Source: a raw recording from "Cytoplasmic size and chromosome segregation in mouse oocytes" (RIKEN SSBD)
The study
The authors make the cytoplasm of mouse oocytes smaller or larger, film controls alongside, and test whether cytoplasmic size matters for the spindle, which forms without centrosomes, and for the chromosomes in meiosis I.

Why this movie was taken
It is one of many oocytes filmed to compare sizes; it was not chosen for what it shows and may be uneventful. Whether this oocyte was halved, doubled or a control was not recorded. Left: confocal fluorescence, a maximum projection of 11 planes 4 µm apart. Green (EGFP channel) is probably spindle microtubules and magenta (mCherry channel) probably chromosomes; both are inferred, as the archive names no markers. Right: transmitted light, middle plane only. There are 162 frames about 5.17 min apart, 0 to 832 min; the stage at time 0 is not recorded. Scale 0.119 µm per pixel, field about 53 µm, so the whole cell may not be in view. Jumps of the field are probably re-centring on the chromosomes. Contrast is fixed for this movie, images are smoothed, bleaching is uncorrected, and 39 frames are missing and black.

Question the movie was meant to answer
How do the spindle and chromosomes behave over time in an oocyte, and does this depend on cytoplasmic size?

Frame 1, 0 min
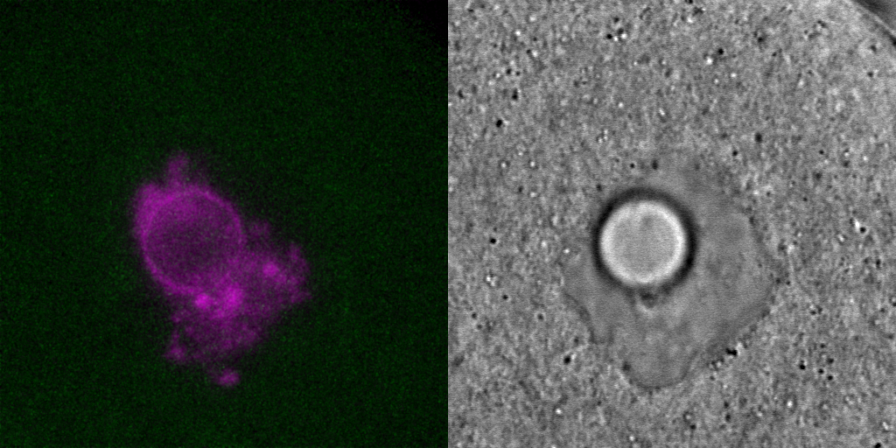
This is a mouse oocyte in late prophase I, with its homologous chromosomes still paired as bivalents inside the germinal vesicle, the large oocyte nucleus. In normal maturation, rising CDK1 activity breaks down the nuclear envelope and condenses the chromosomes. With no centrosomes, microtubules then grow around the chromosomes from many acentriolar organizing centres, which sort into a bipolar spindle. The spindle aligns the bivalents, moves to the cortex and segregates homologues into the egg and a small polar body. The experiment asks whether the volume of cytoplasm, which supplies spindle material and dilutes nuclear factors, affects how reliably this works.

Here the nucleus is intact: it is a granule-free territory with one nucleolus about 10 µm across, and it still keeps out much of the presumed microtubule reporter that fills the cytoplasm. Its outline is angular and indented, which a living envelope can show when the surrounding cytoskeleton pushes on it, so the shape alone does not announce breakdown. The presumed chromatin marker rims the nucleolus, a surrounded-nucleolus arrangement typical of fully grown, transcriptionally quiet oocytes. The rest spreads as diffuse patches with brighter foci, probably clustered pericentromeric heterochromatin, and individual bivalents are not yet resolved. No spindle has assembled. The oocyte fills most of the field, with its edge crossing only one corner; the chord from there to the opposite corner is about 70 µm, as in an ordinary whole mouse oocyte (70-80 µm; PMC4728387) and larger than expected of a halved one.

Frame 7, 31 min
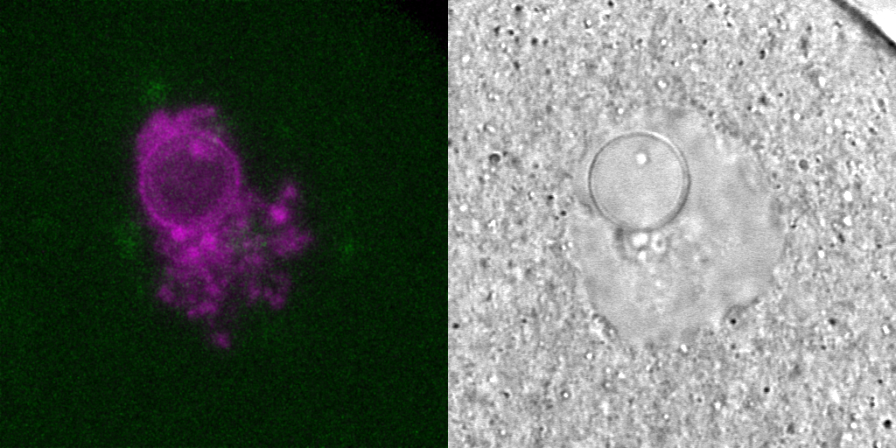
The oocyte is holding its germinal vesicle while microtubule-organizing centres become active around it. Small patches of the presumed microtubule reporter appear at the nuclear border by about 10 min and are roughly three times stronger by 31 min, at several points around it. They are probably acentriolar organizing centres, whose nucleation can rise before the envelope breaks. One patch also lies over the chromatin; in a projection this is more likely above or below the nucleus than inside it.

The chromatin looks clumpier than at the start, but it still covers the same area, about 400-450 µm², and still rims the nucleolus. It is therefore rearranging or turning rather than condensing into bivalents.

The nucleolus persists, cytoplasmic granules stay out, and the nucleus still holds less reporter than the cytoplasm, so the envelope remains a working barrier. Its outline is now rounder with a scalloped edge, probably because the cytoskeleton around it deforms a soft but intact envelope; a changed focal plane may contribute.

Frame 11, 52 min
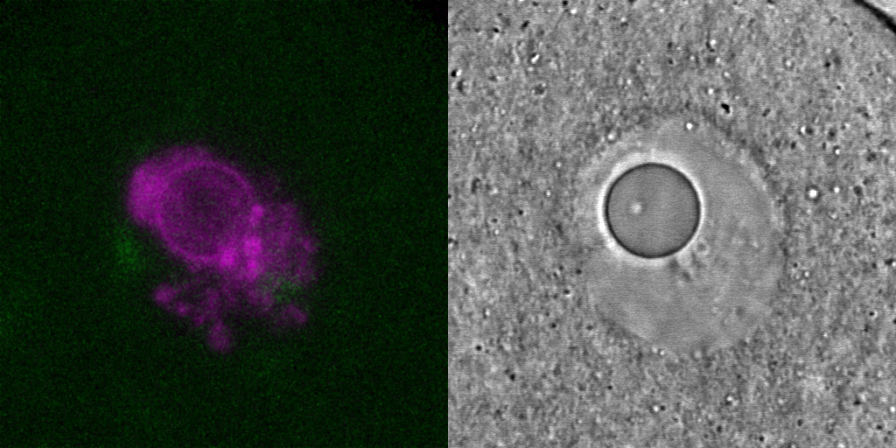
The oocyte keeps its germinal vesicle intact while its organizing centres gather into fewer, stronger foci. By 41-52 min the several patches of microtubule reporter have reduced to two dominant ones, one beside the nuclear border and one over the chromatin, while the others fade. Clustering is likely, as known in mouse oocytes before breakdown, although no merger is visible. There is no spindle.

At 52 min the granule-free nucleus surrounds a nucleolus of unchanged size, and its border is a smoother oval, so the earlier angles and scallops were passing deformations and not the start of disassembly. The presumed chromatin marker forms a broad cap on one side of the nucleolus and bright clumps on the other, but its strands are no more separate than at 31 min. The chromatin is rearranging without condensing, and nuclear rotation and the shifted focus could explain much of this.

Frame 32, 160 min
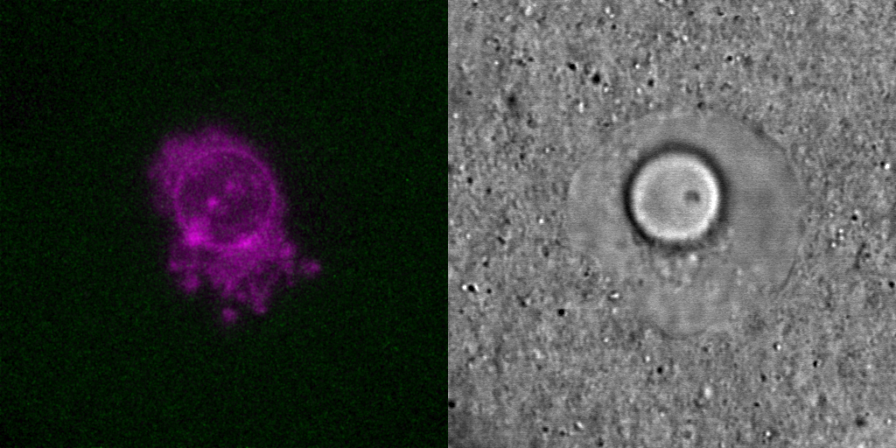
The oocyte is still in prophase I at 160 min: its nucleus excludes granules and the microtubule reporter, keeps a continuous border, and has an undiminished nucleolus. In mouse oocytes released from cAMP-maintained arrest, breakdown usually comes within one to two hours, and three other oocytes from the same study broke down within about 40 min of their first frame. CDK1 has therefore probably not been activated enough here. Continued inhibition, delayed release, low competence or damage could explain this.

The two microtubule-reporter patches flatten along the nuclear border from about 67 min, last to 83 min and are undetectable by 103 min. Flattening fits the stretching of organizing centres along the envelope known in mouse oocytes (PMC4501430). They then probably dispersed or left the imaged planes; bleaching is too slight to explain the loss, since the cytoplasmic signal falls only modestly. They did not build into a spindle.

The chromatin rearranges without condensing into bivalents. An outlying cluster that stands apart at 103-124 min is no longer separate by 145-160 min, while bright, probably pericentromeric foci remain on the nucleolar rim. Nuclear rotation probably contributes. The nuclear outline varies between rounded and lobed, as expected if cytoskeletal agitation deforms an intact envelope.

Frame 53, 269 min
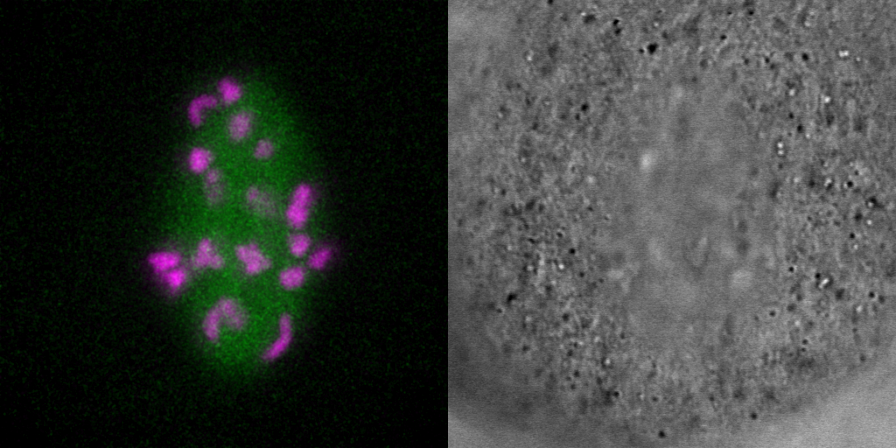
The oocyte has resumed meiosis and is now in prometaphase I. Breakdown falls between 165 and 176 min: at 165 min the nuclear border and nucleolus are still intact and the nucleus excludes the microtubule reporter, and by 176 min border, nucleolus and exclusion are all gone. Chromatin contracts at once by about a quarter into bright masses and threads. CDK1 activity probably crossed its switch-like threshold, so entry was simply late in the recording.

Microtubule reporter brightens among the chromosomes from 181-186 min, and by 196 min they form a compact cluster within it, as expected if chromatin and acentriolar organizing centres promote assembly together. The microtubule mass then grows rapidly, excludes granules and lengthens from about 20 µm at 202 min into a broad ovoid about 36 by 20 µm by 269 min. On the way it is lopsided, tapering at one end at 248-258 min. Antiparallel motors such as kinesin-5 probably drive this elongation.

The bivalents are now individually resolved but spread along nearly the whole spindle, many near its edges, without a metaphase plate. Elongation has therefore outpaced alignment, and stable kinetochore attachments probably remain few. The oocyte outline around the spindle is now only about 58-60 µm across, against at least 70 µm around the nucleus, so the spindle probably lies off the cell's equator along the viewing direction.

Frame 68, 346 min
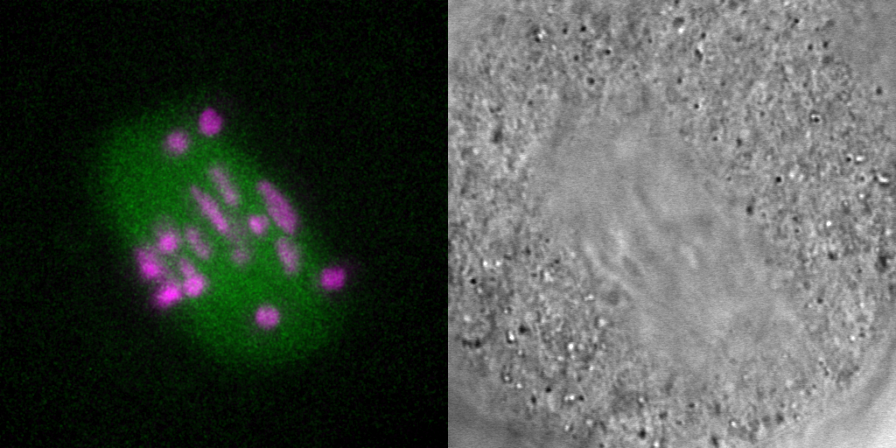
The oocyte has moved from lengthening its spindle to orienting its bivalents on it. The spindle is still about 36 µm long and 20 µm wide, so outward pushing by antiparallel motors is probably now balanced. Several bivalents near the middle have become slender rods parallel to the spindle axis. A first group lies side by side by 305 min, and more do by 346 min. This is the shape expected when sister kinetochores of each homologue attach to one pole and chiasmata resist the pull, so biorientation has probably begun.

It is incomplete. A cluster remains on one flank near the equator, and two compact, round bodies lie toward each pole, 10–13 µm from the equator. These could be mono-oriented bivalents or univalents; their shape alone cannot decide. Homologues are not segregating as a set.

The poles remain broad. The spindle axis has turned by roughly 35–40°, but whole-oocyte rotation could explain this. The oocyte outline in the spindle's plane stays near 60 µm across, well short of the full diameter, so the spindle is probably away from the cell centre along the viewing direction; movement in that direction cannot be followed directly.

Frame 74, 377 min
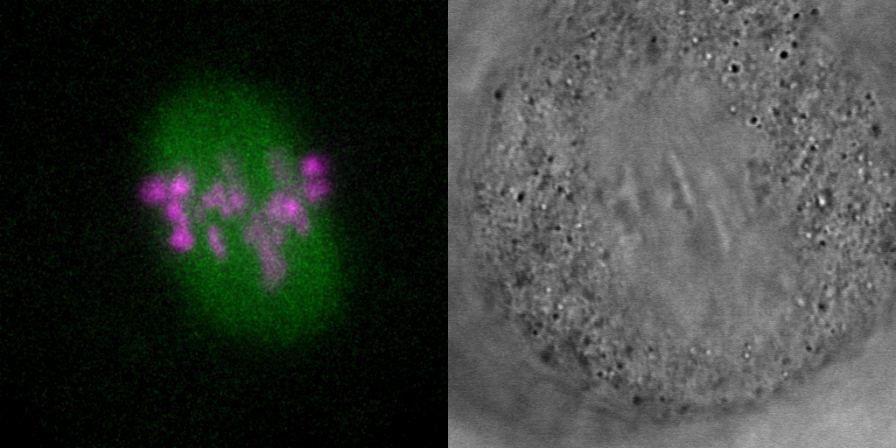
The oocyte is congressing its bivalents, drawing them from a scattered array into a broad belt around the spindle equator. By 362 min no compact body remains deep in one spindle half, while stragglers persist in the other; by 377 min most chromatin lies within about 6 µm of the equator. Kinesin motors and maturing kinetochore attachments probably drive this. Recovery of the polar outliers fits mono-oriented bivalents, though I cannot track each body or exclude univalents.

Alignment is unfinished: compact chromosomes sit on both flanks, and an elongated mass reaches about 9 µm toward one pole, either a stretched bivalent or overlapping ones. Fewer clear rods are visible, so biorientation has not demonstrably advanced. There is no anaphase.

The spindle shortens slightly in projection, from about 35 to 32 µm, and turns back and forth. The oocyte outline around it shrinks from about 60 to 52 µm with blurred edges. Because the same cell measured at least 70 µm across around its nucleus, this plane now probably cuts a cap near the cell surface: the spindle is moving toward the cortex along the viewing direction. In other mouse oocytes that migration comes about 4-7 h after breakdown (PMC6168559). The narrow outline is therefore not evidence of a halved oocyte.

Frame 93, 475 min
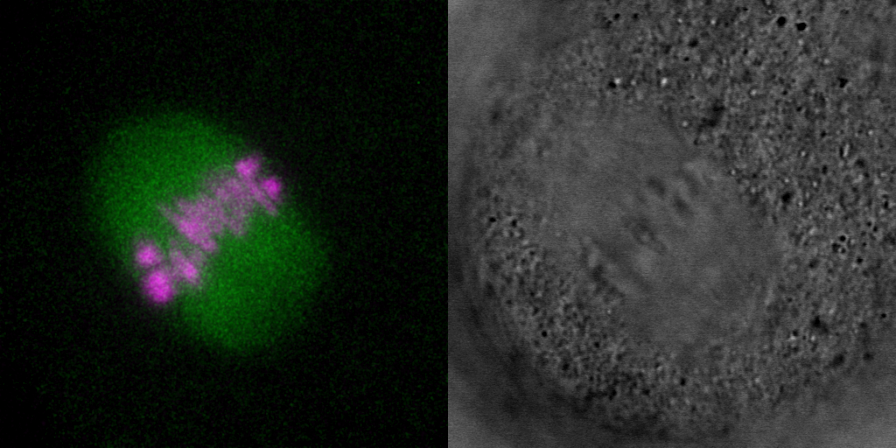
The oocyte has completed most of its congression and now holds its bivalents in a metaphase-like plate, reached after a setback rather than smoothly. From 393 min more bivalents stretch into slender rods along the spindle axis, as expected if homologues pull on opposite poles against their chiasmata. At 408 min, however, several chromosomes lie in one spindle half, and at 424 min a compact one sits on the spindle's edge about 9 µm from the equator. By 444 min none remains there, so it probably lost or corrected a faulty attachment and was carried back, though I cannot follow it continuously.

By 475 min the array is about 8 µm deep across a 20 µm-wide spindle. Two compact bodies persist at each flank, perhaps poorly stretched bivalents, univalents or the two halves of one bivalent. Homologues have not separated about five hours after breakdown; in mouse oocytes anaphase I often comes later, so this need not be checkpoint arrest. Spindle length is little changed and its ends remain broad.

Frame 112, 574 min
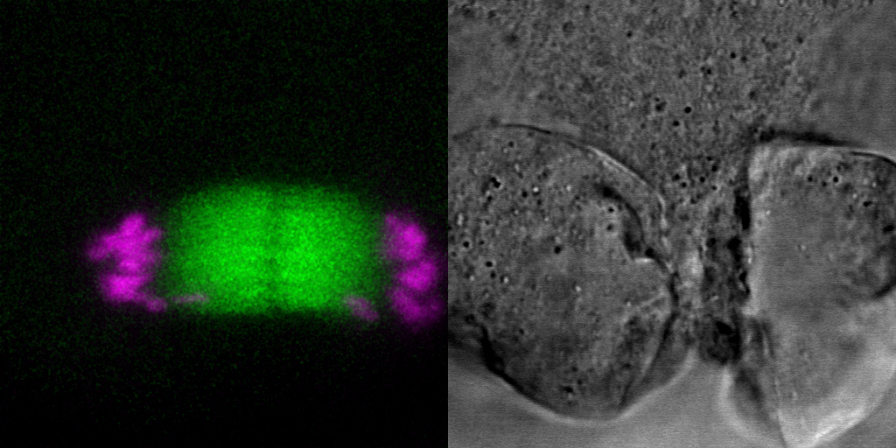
The oocyte has entered anaphase I, pulling its homologues into two sets and starting to divide. The plate is tight by 491–506 min and still unsplit at 522 min; each flank's paired bodies straddle the equator, which favours two homologues of one bivalent over univalents. Onset falls in the unfilmed gap between 522 and 553 min, about 5.8–6.5 h after breakdown, so there was no prolonged arrest. Separase has presumably cleaved arm cohesin, releasing the chiasmata.

The sets are already about 18 µm apart at 553 min and move to 25 µm at 558 min and 33 µm at 574 min, so separation slows. The spindle lengthens from about 30 µm at metaphase to 40 µm at 553 min, fitting anaphase B sliding together with movement of the sets toward the poles. One flank lags: chromatin trails across the midzone at 553–558 min, breaks into pieces by 563 min, and by 574 min trails from opposite sets, so late-separating homologues probably parted.

Between the sets, microtubules form a shorter, brighter, narrower band. Its dark midline probably marks antiparallel overlap where crosslinkers exclude the reporter. From 553 min the surface bulges into a lobe around each set, with a cleft over the midzone, seen face-on against the rest of the oocyte. Both poles probably induced cortical protrusion, as expected of a spindle lying just under and parallel to the cortex, so it had reached the surface by then. The band is still 15 µm wide, so cytokinesis is incomplete, and neither lobe is clearly a small polar body.

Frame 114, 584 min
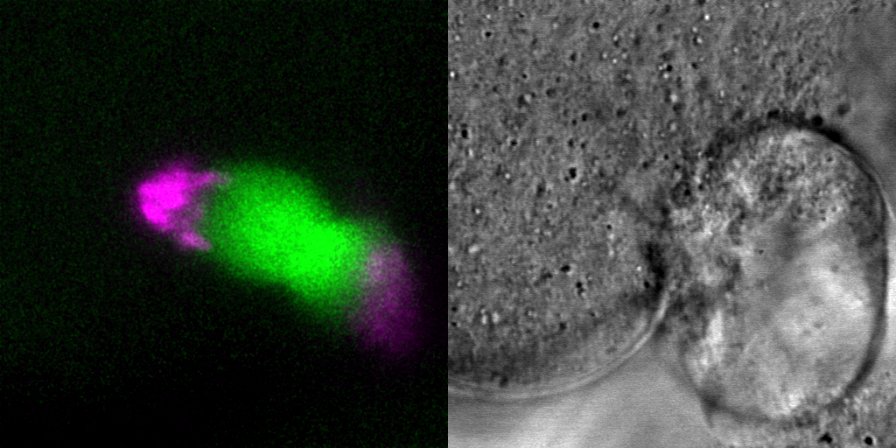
The oocyte has broken the symmetry of its division: one lobe is becoming the polar body while the other returns to the main cytoplasm. The cleft around the inner lobe is only a fragment by 579 min and undetectable by 584 min, leaving continuous granular cytoplasm, while the outer lobe rounds into a swelling about 24 by 35 µm, large for a first polar body. In mouse meiosis II, chromatin at both poles can likewise raise paired protrusions, one of which retracts as the spindle rotates. Cortical contractility probably acts similarly here, though a single middle plane could hide a remaining cleft.

The axis swings roughly 25°, and the midzone brightens and pinches to about 11 µm beside the polar body as its dark midline fades, fitting an ingressing ring bundling microtubules. Cytokinesis remains incomplete.

The inner set compacts and keeps two trailing arms, with no chromatin bridge visible. The outer set blurs and dims, probably tilting out of the imaged planes, so the shorter 29 µm separation is not evidence of chromosomes returning.

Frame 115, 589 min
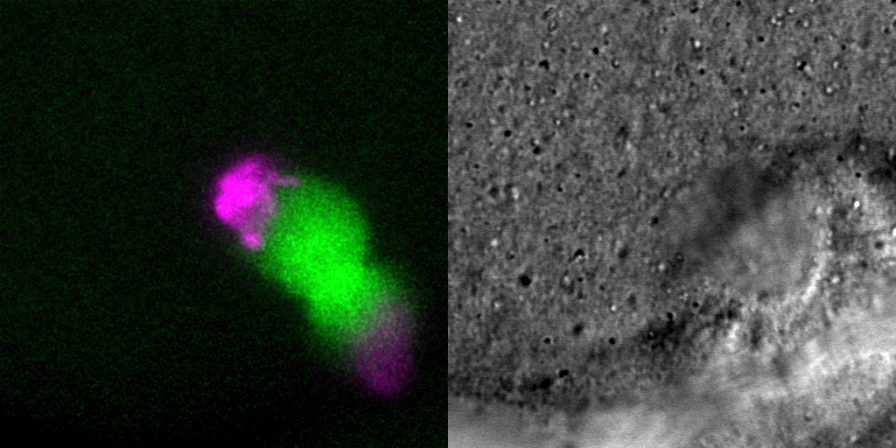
The oocyte is still pinching its spindle midzone between the two homologue sets, while the whole spindle keeps swinging. The microtubule array is now a clearer hourglass, notched on both sides. Its brightest part is a waist about 10 µm wide, little narrower than at 584 min. A contractile ring is probably pressing antiparallel bundles together, but the waist is still wide and continuous, so cytokinesis is unfinished.

The axis turns roughly another 20–25°, probably because the oocyte or its polar body rolls as the cortex contracts. The polar body's outline is lost in the shifted transmitted-light plane, so its size cannot be compared. The outer set stays dim and blurred, and the sets appear only about 25 µm apart; tilt out of the imaged planes explains this better than homologues returning.

The inner set remains in granular cytoplasm without a visible cleft, which supports retraction of the inner lobe. One trailing arm shortens to a knob while the other persists, so late chromosome arms are probably still being gathered in.

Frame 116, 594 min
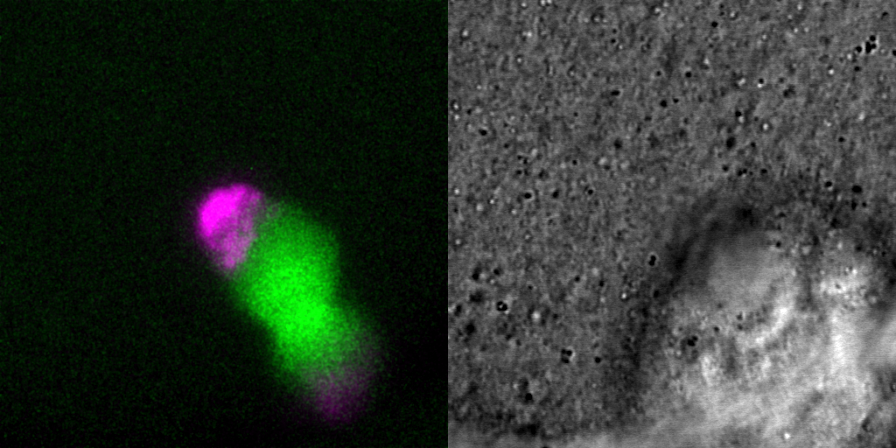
The oocyte is gathering its retained homologues into one compact mass while cytokinesis makes little visible headway. The thin arm still trailing from the inner set at 589 min is gone by 594 min, and the knob on the other side has merged into a smooth cap, densest on its poleward face. Trailing arms are probably being reeled in as kinetochore fibres shorten and chromatin compacts, though tilt could hide a thin arm. No chromatin crosses the midzone.

The microtubule waist stays about 9–10 µm wide and continuous, so I see no further ring closure. The spindle turns only about another 12°, roughly half the previous step, and the outer set fades further. A curved border now outlines a region overlapping the spindle's inner half, perhaps the polar body rolling over or under the oocyte. That would fit continued tilt, which also makes the unchanged 25 µm separation a poor measure of anaphase progress.

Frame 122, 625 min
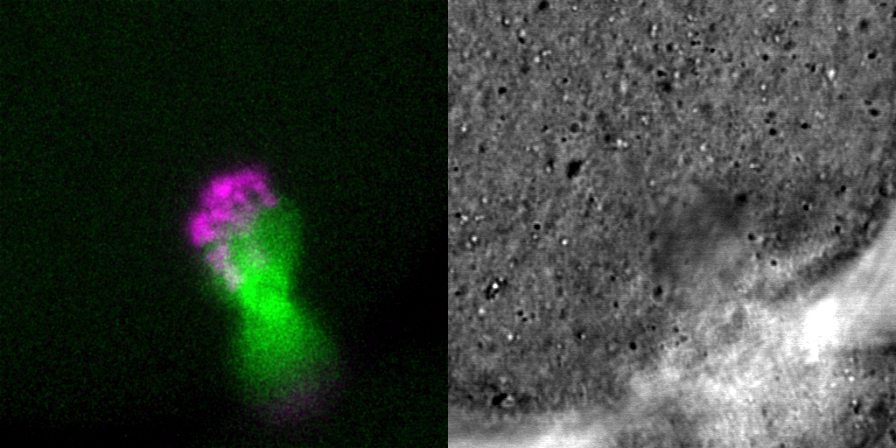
The oocyte is slowly tightening its division site, while the homologues it will keep spread out again. The waist of the midzone narrows by about a quarter, to roughly 6 µm, and by 625 min the oocyte's surface runs inward toward it on one side. This fits a contractile ring squeezing antiparallel bundles beside the polar body, though microtubules still cross and the opposite side of the furrow is not visible.

From 610 min the inner cap becomes lumpy, and by 625 min it resolves into separate, still condensed chromosomes. Some trail along one spindle flank to within a few micrometres of the waist, so the compact mass of 594 min was only a passing state. Tilt or a change of focus may help reveal chromosomes that overlapped before. Weakening poleward force during midzone reorganization could also let them slip back. No chromatin visibly crosses the waist. The fading outer set still prevents a reliable measure of separation, and the axis turns only another 15° or so.

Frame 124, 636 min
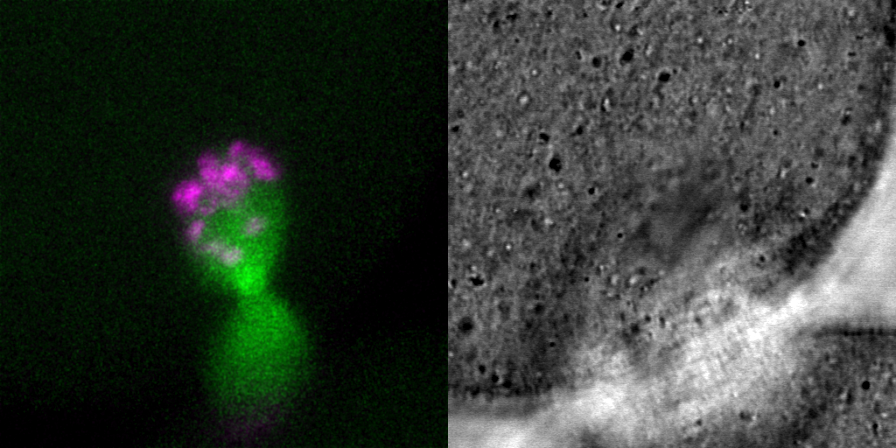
The oocyte is now tightening its division site quickly: the midzone waist loses a further third in roughly 10 min, down to about 4 µm, some three times faster than over the previous half hour. The contractile ring is probably compressing the remaining antiparallel microtubules into a midbody-like bridge. The reporter still crosses the neck, so the polar body is not demonstrably cut off. The oocyte's border runs in to the neck on one side. The granular body facing it across a wedge has the broad, gently curved edge of a whole cell and is probably a neighbour; the polar body more likely makes the bright, out-of-focus patch over the outer microtubules.

On either side, the microtubules round into broad lobes as the central bundle dominates less. The retained chromosomes remain condensed and separate further, with several lying over the inner lobe within about 5 µm of the neck. Persistence across frames makes real loosening more likely than a focus change alone. They show no decondensation or nucleus, consistent with the known direct passage toward meiosis II. No chromatin visibly crosses the neck, while the faint outer set still cannot be assessed.

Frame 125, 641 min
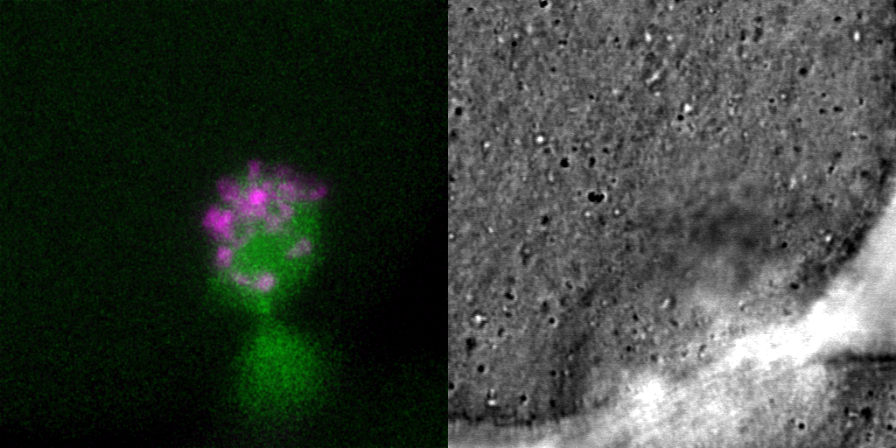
The oocyte has almost finished dividing its spindle, with the bright bundle at the neck giving way in one interval to a faint thread about 2 µm wide. The contractile ring has probably closed around a midbody as the antiparallel bundles were compacted or disassembled. The reporter dims at the neck far more than in the lobes, so bleaching or tilt alone is an unlikely cause. The neck lies where the oocyte's border runs inward, supporting division between oocyte and polar body, although the polar body itself is out of focus. Residual signal in the neck means abscission is not shown.

The retained microtubules round into a mass about 13 µm across, and the condensed chromosomes lie over its top, flanks and neck side. This peripheral arrangement probably marks the collapsing anaphase array being reused for meiosis II assembly, but no bipolar spindle is evident. No chromatin is seen crossing the neck, and the outer set is now undetectable, most likely lying outside the imaged planes.

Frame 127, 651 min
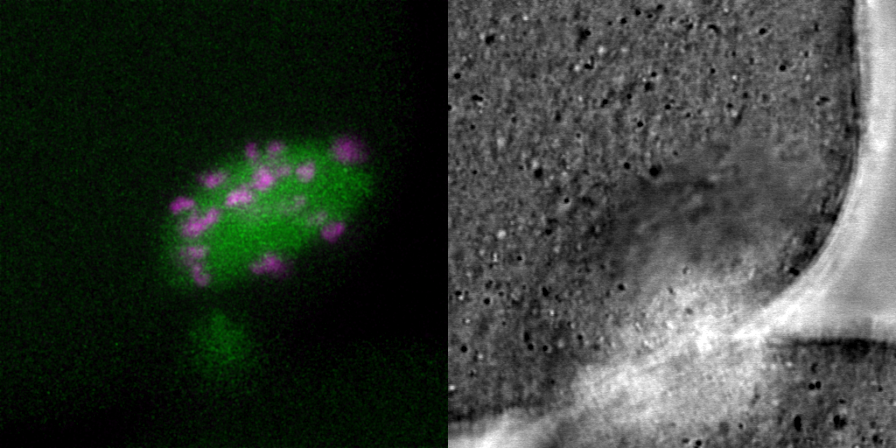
The oocyte is assembling its meiosis II spindle straight from what remained of anaphase I, with no visible interphase. In about 10 min the retained microtubule mass lengthens from roughly 17 to 27 µm at nearly constant width. Its new long axis swings by about 65°, to lie across the former anaphase axis and near the oocyte's border. Persistent or rising CDK1 activity probably sustains nucleation around the chromosomes while antiparallel motors push the array apart, although an already elongated mass turning into view could account for some of the change.

The condensed chromosomes separate into distinct bodies along the spindle's whole length, mostly at its edges, so the loosening seen from 625 min now looks like real redistribution. As in meiosis I, elongation outpaces alignment, and there is no metaphase II plate.

No thread can be seen through the neck in this frame, and the microtubules on the presumed polar body's side shrink and dim, through disassembly or tilt. Because that side is leaving focus, membrane abscission remains unproven.

